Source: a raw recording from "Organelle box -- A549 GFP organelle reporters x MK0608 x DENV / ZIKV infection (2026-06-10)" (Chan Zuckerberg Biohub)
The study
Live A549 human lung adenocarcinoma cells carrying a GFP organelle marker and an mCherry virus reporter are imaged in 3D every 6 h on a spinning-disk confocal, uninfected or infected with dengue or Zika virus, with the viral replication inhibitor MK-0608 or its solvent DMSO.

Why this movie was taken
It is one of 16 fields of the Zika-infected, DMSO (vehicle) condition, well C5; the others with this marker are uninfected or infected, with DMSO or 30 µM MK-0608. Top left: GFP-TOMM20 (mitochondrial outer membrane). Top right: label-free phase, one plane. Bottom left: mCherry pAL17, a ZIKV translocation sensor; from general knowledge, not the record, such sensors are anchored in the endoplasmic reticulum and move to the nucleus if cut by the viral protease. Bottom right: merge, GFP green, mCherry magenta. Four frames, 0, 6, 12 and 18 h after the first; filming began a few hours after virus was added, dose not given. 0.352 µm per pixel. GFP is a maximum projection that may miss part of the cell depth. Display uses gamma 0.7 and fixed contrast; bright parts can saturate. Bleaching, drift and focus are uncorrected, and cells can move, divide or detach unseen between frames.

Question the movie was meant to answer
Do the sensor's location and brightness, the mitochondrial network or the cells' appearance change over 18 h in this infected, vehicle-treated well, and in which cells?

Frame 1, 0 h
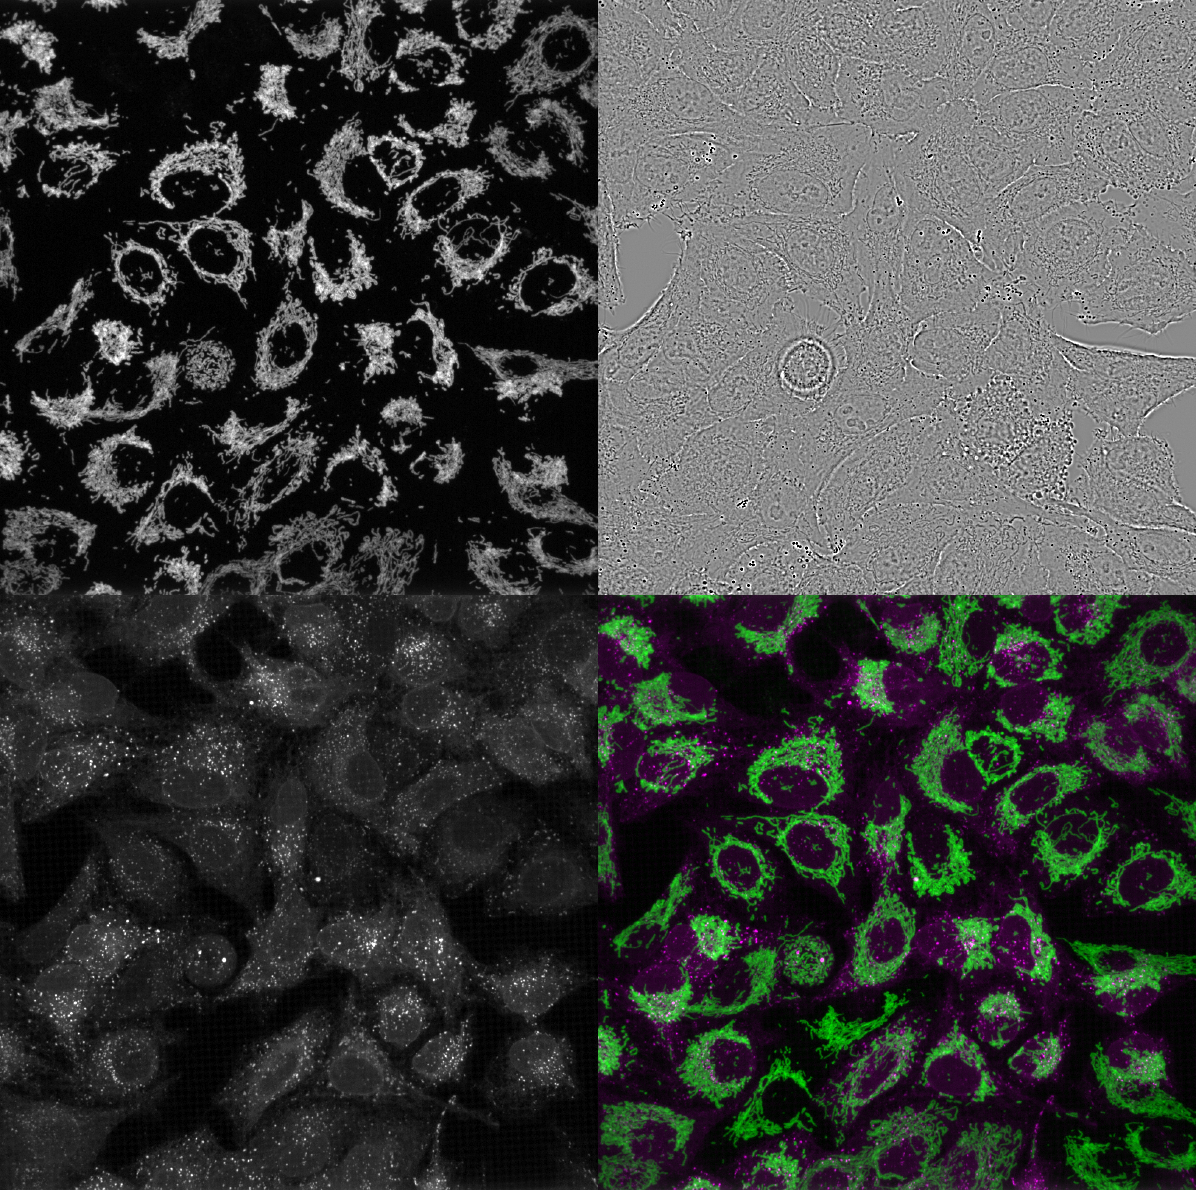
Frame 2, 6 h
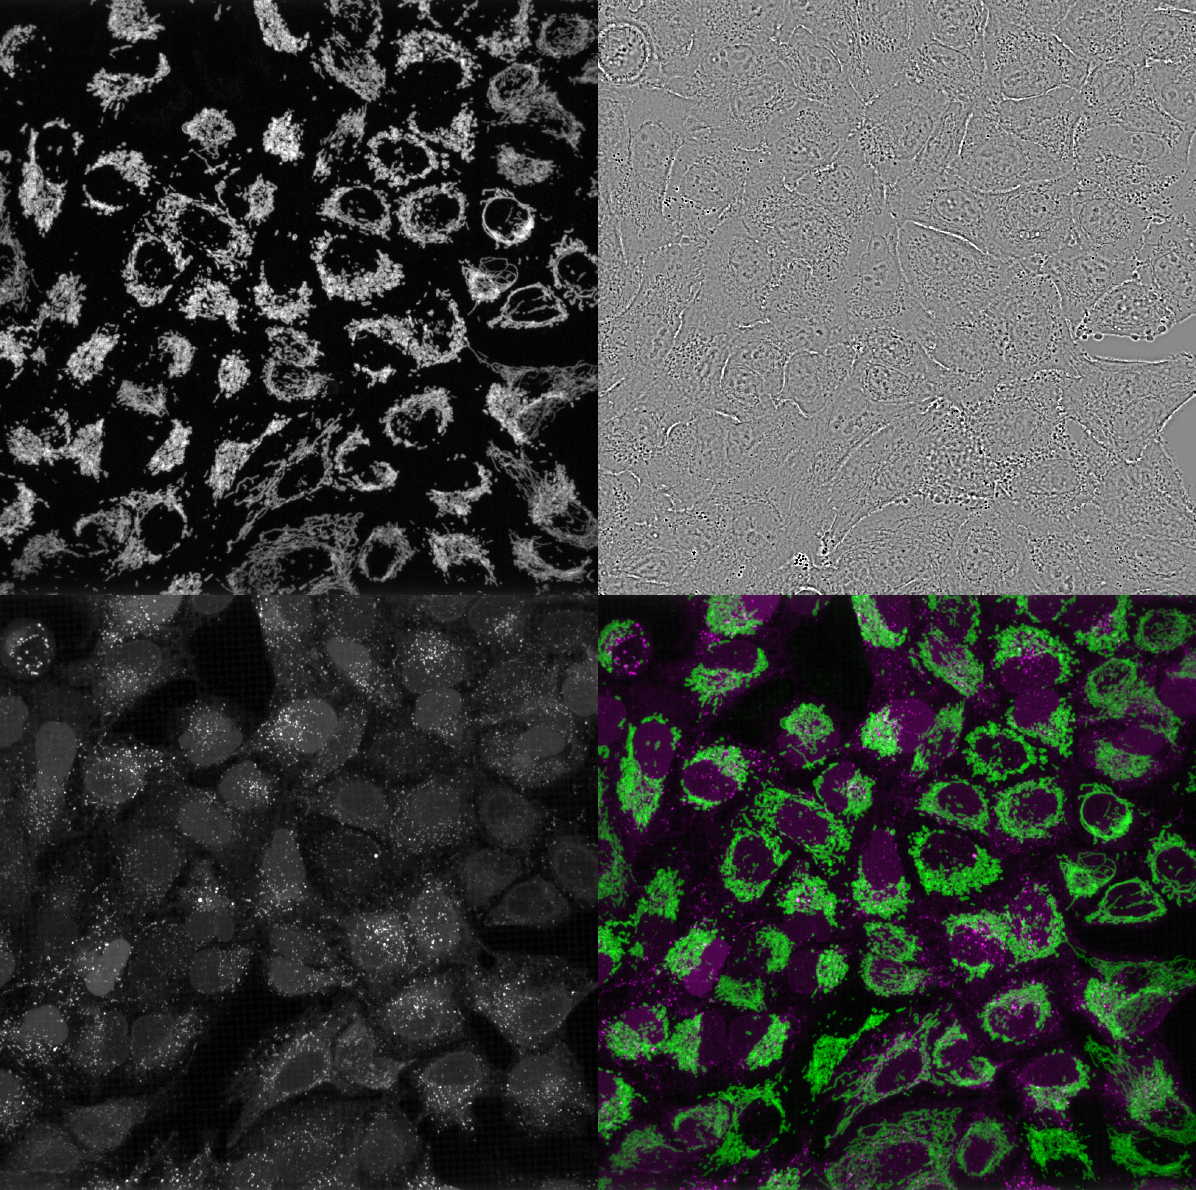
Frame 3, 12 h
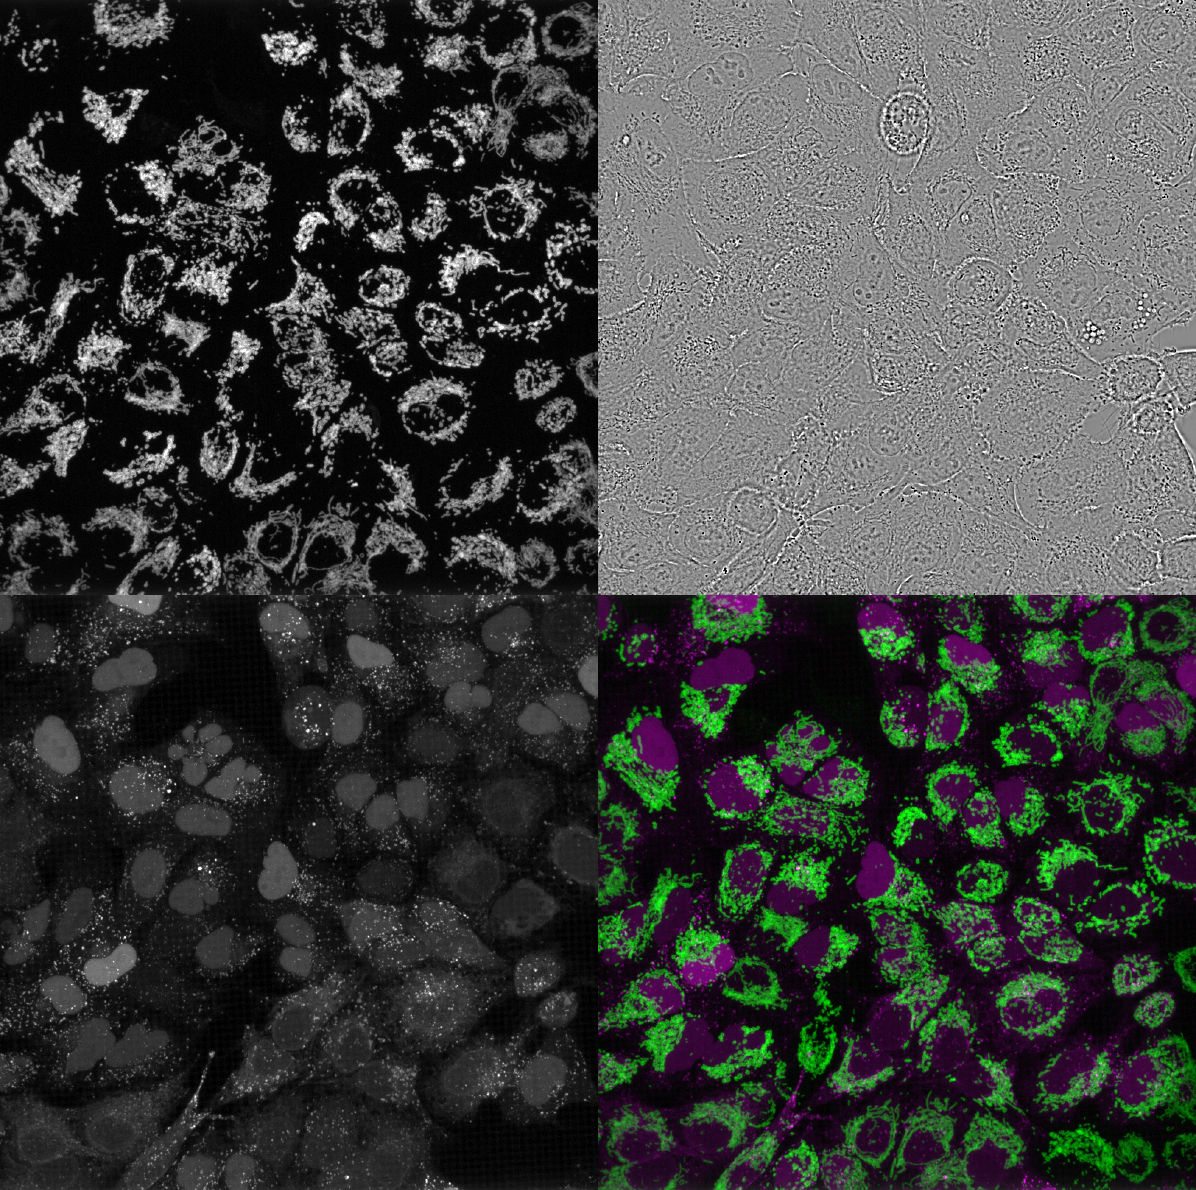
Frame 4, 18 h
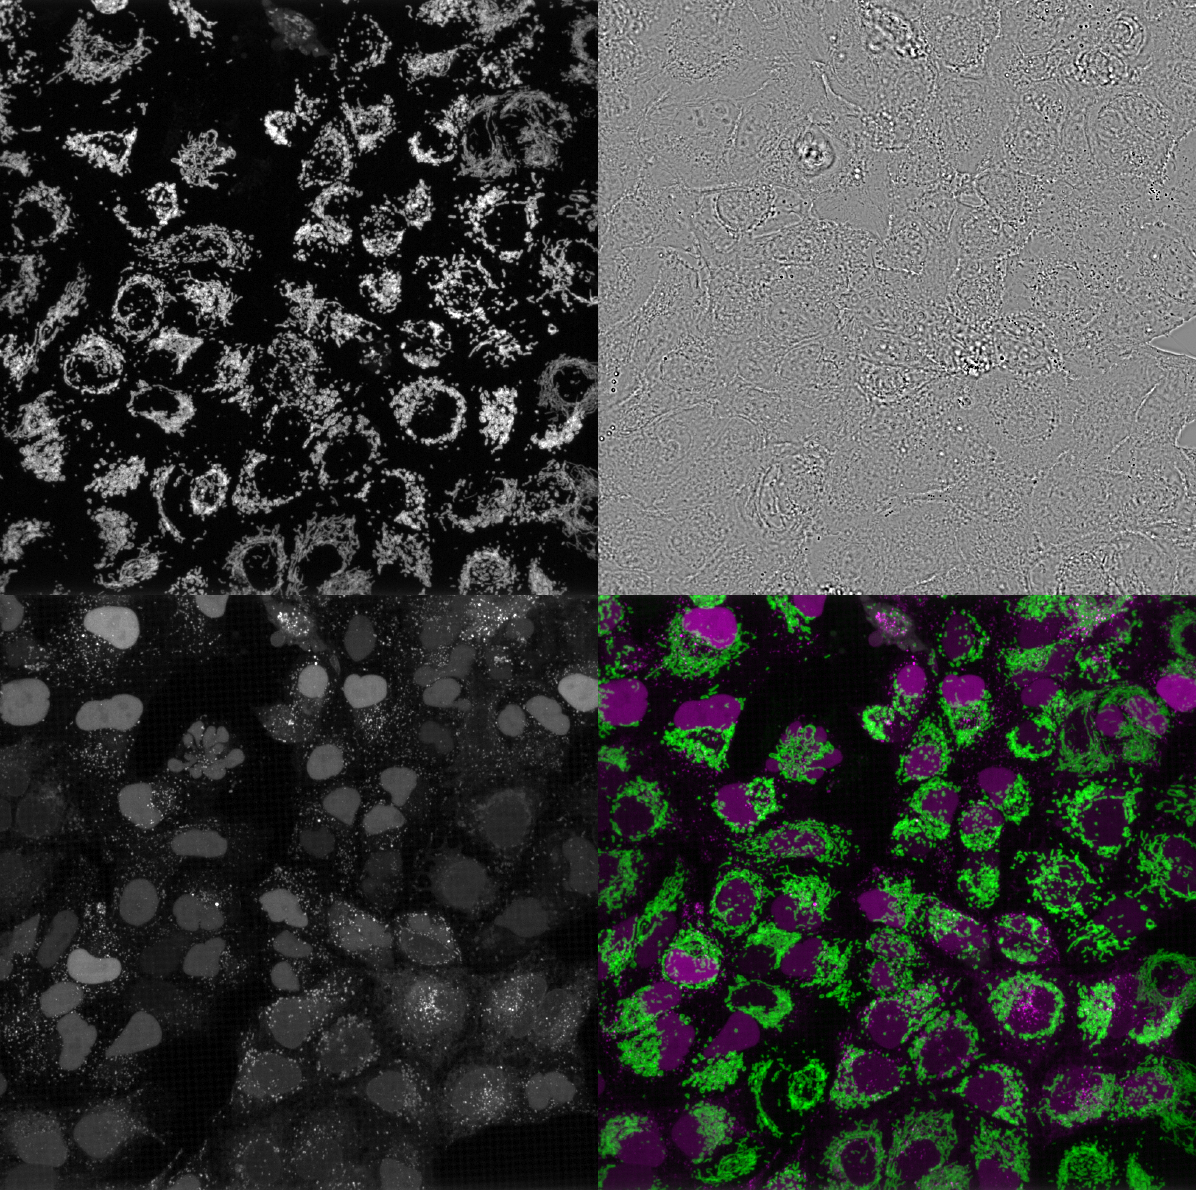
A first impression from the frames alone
An interphase-like nucleus becomes a sensor-filled rosette that gains lobes while its cell compacts. Frames: a nucleus that was single at 6 h has about six petals at 12 h and about ten at 18 h, arranged around sensor puncta. The petals still hold mCherry at 18 h. Between 12 h and 18 h the whole figure becomes smaller, and a compact round body appears at the same place in phase, so lobing and contraction go together. Knowledge: Zika can assemble a centrosome-centred replication compartment that indents nuclei, and can disturb centrosomes and spindles. Inference: either microtubule or actin pull on one interphase nucleus, or mitotic slippage that produced many micronuclei. Petals that keep mCherry argue for largely sealed nuclear envelopes and against late apoptotic breakdown, although early apoptosis or another cell lying on top is not excluded.

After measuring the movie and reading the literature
Zika-infected cell's nucleus becomes a flower of lobes
In one cell infected with Zika virus, an almost round nucleus was replaced within six hours by a flower of about six and later nine or ten lobes around a central cluster of material, and three similar flowers were found in two of three other fields of the same well.

What could not be tested comes first. There is no virus, DNA, envelope, microtubule or cell-death marker, nothing was recorded between 6 and 12 h, and uninfected nuclei are poorly outlined by the sensor. So the cause and the mechanism of what follows are open.

What is seen is clear. The sensor fills the nucleus once cut by the viral protease (general knowledge) and so outlines it. In the named cell a single, mildly notched nucleus at 6 h, with puncta and mitochondria on one side, becomes about six petals at 12 h and nine or ten at 18 h, round a hub of puncta and looping mitochondria. The puncta's centre moves from 3.4 um off the nuclear centre to 0.7 and then 1.9 um. Petals keep their sensor.

One part of the first reading fails: the rosette does not shrink from 12 to 18 h (hull 375, then 388 um2). A compact phase body does appear over it, but in one plane it could be this cell rounding up or something on top. The lobed neighbour disappears meanwhile.

I count four rosettes of five or more lobes in three of four infected, vehicle-treated fields, all one well. C5_12 has only two- to four-lobed nuclei. A crown-shaped nucleus appears in the drug-treated infected field at 18 h. None was seen in one uninfected field, where nuclei in phase look oval, a soft control judged by eye.

Several results go against the simple story. Only one of the four rosettes was followed from a near-round nucleus. One was already lobed at 0 h before its sensor moved. The main rosette splits into three to five pieces at 12 h, and into two or three at 18 h at higher thresholds. Several lobed nuclei lie in adjacent pairs, as daughters would. One case that looked lobed did not measure so.

I still favour an interphase nucleus indented from several sides by a perinuclear compartment, at about 55%, because the hub precedes the petals and graded shapes exist. Failed mitosis is the main rival (30%). Zika is already known to bend the nucleus into a bean round a centrosome-centred compartment (PMC8699624), so what is left as new is the number of lobes and their appearance within hours. Another study reports that compartments converge without microtubules or actin (PMC10754076), against pulling. Another rosette lost its sensor by 18 h, so death may follow.

The record reports nothing on nuclear shape, and I found no account of many-petalled nuclei in Zika infection in the open papers searched. Dense imaging from 6 to 12 h with DNA, lamin and centrosome labels, and shape counts on the archive's virtual nuclear channel in all wells, would decide.

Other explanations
1) Failed or abnormal mitosis leaving micronuclei or lobed daughters, about 30%. For: 6 h gaps, pieces at 12 h, adjacent lobed pairs, two small nuclei at 6 h near where one large one lay at 0 h; Zika is reported to disturb mitosis in neural progenitors (PMC5180086, PMC9093132, abstracts only). Against: main nucleus is single and interphase-like at 6 h, the hub is present before the petals, no rounded stage caught in this cell; but a mitosis between 6 and 12 h is not excluded.
2) Early apoptosis as sole cause, about 10%. For: compact phase body at 18 h; another rosette (C5_11, 323,420) lost its sensor by 18 h with a granular round body in phase; neighbour vanished. Against: unremarkable phase at 12 h, mitochondrial loops and sensor retained at 18 h; apoptotic-looking cells in C5_2 show scattered round blebs instead. Death as a later stage is plausible.
3) Overlapping cells, about 5% for the petals: against, petals are far smaller than neighbouring nuclei and one mitochondrial system weaves among them. Open for the phase body.
4) Lobed nuclei as ordinary variation in this cell line, made visible only because translocated sensor fills the nucleus: may explain part of the mild lobing (notched nuclei at 0 h in C5_2 and the MK-0608 field) and cannot be ruled out by the soft control.
5) Display or segmentation artefact: does not explain the petals, which are in raw pixels and matched by mitochondrial loops.

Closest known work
Nearest opened: PMC8699624. In Zika-infected SNB19 cells a toroidal ER compartment forms round the centrosome and the nucleus is 'typically distorted into a concave bean-like shape' at 24 h, with microtubules at its core and surface. Same: nucleus indented by a perinuclear hub. Left as new: many petals rather than one hollow, in live A549 cells.
PMC13517270 (opened): Zika compartments assemble round the centrosome, toroidal 96% of the time; NS3 alone makes a similar structure; no match for lobed, deformed or reniform.
PMC10754076 (opened): live imaging of Zika compartments converging near the nucleus; its abstract says this is independent of microtubules and actin, which counts against the pulling idea; no nuclear lobing found in passages searched.
PMC5915449 (opened): Vero cells, perinuclear factories near mitochondria; late nuclear fragmentation put down to apoptosis.
PMC13288479 (opened): asymmetric viral vesicle clusters in A549; no nuclear lobing found with the words searched.
PMC9640912 (opened): DENV protease reporter that moves to the nucleus; no lobing in passages found.
PMC12863304 (opened): paclitaxel bundles deform interphase nuclei, while multimicronuclei arise only after division; both mechanisms, different setting.
Abstracts only: PMC8019731 (microtubules needed for neutrophil nuclear hypersegmentation); PMC5180086, PMC9093132 (Zika mitotic abnormalities).

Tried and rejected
Automatic solidity across six movies: rejected, because in the uninfected field it outlines whole cells (15 of 21 objects below 0.80 at 18 h), so taken literally it ran against an infection-specific effect; no frequency is claimed. Shrinkage of the nuclear figure: not found. Hand-centred lobe count: supports 4 rosettes, rejects C5_2 (535,235), and shows the C5_12 example to be two nuclei; the C5_11 (518,262) count of 6-14 is unstable because neighbours enter the circle. Projection: GFP is a maximum projection and how the mCherry plane was made is not stated, so overlap in depth can merge or separate petals and can place mitochondria falsely 'inside' the hub; it cannot create the petals themselves. Selection: rosettes were chosen by eye, unblinded. Not opened: the second uninfected DMSO field, both uninfected+MK-0608 fields and the second infected+MK-0608 field.

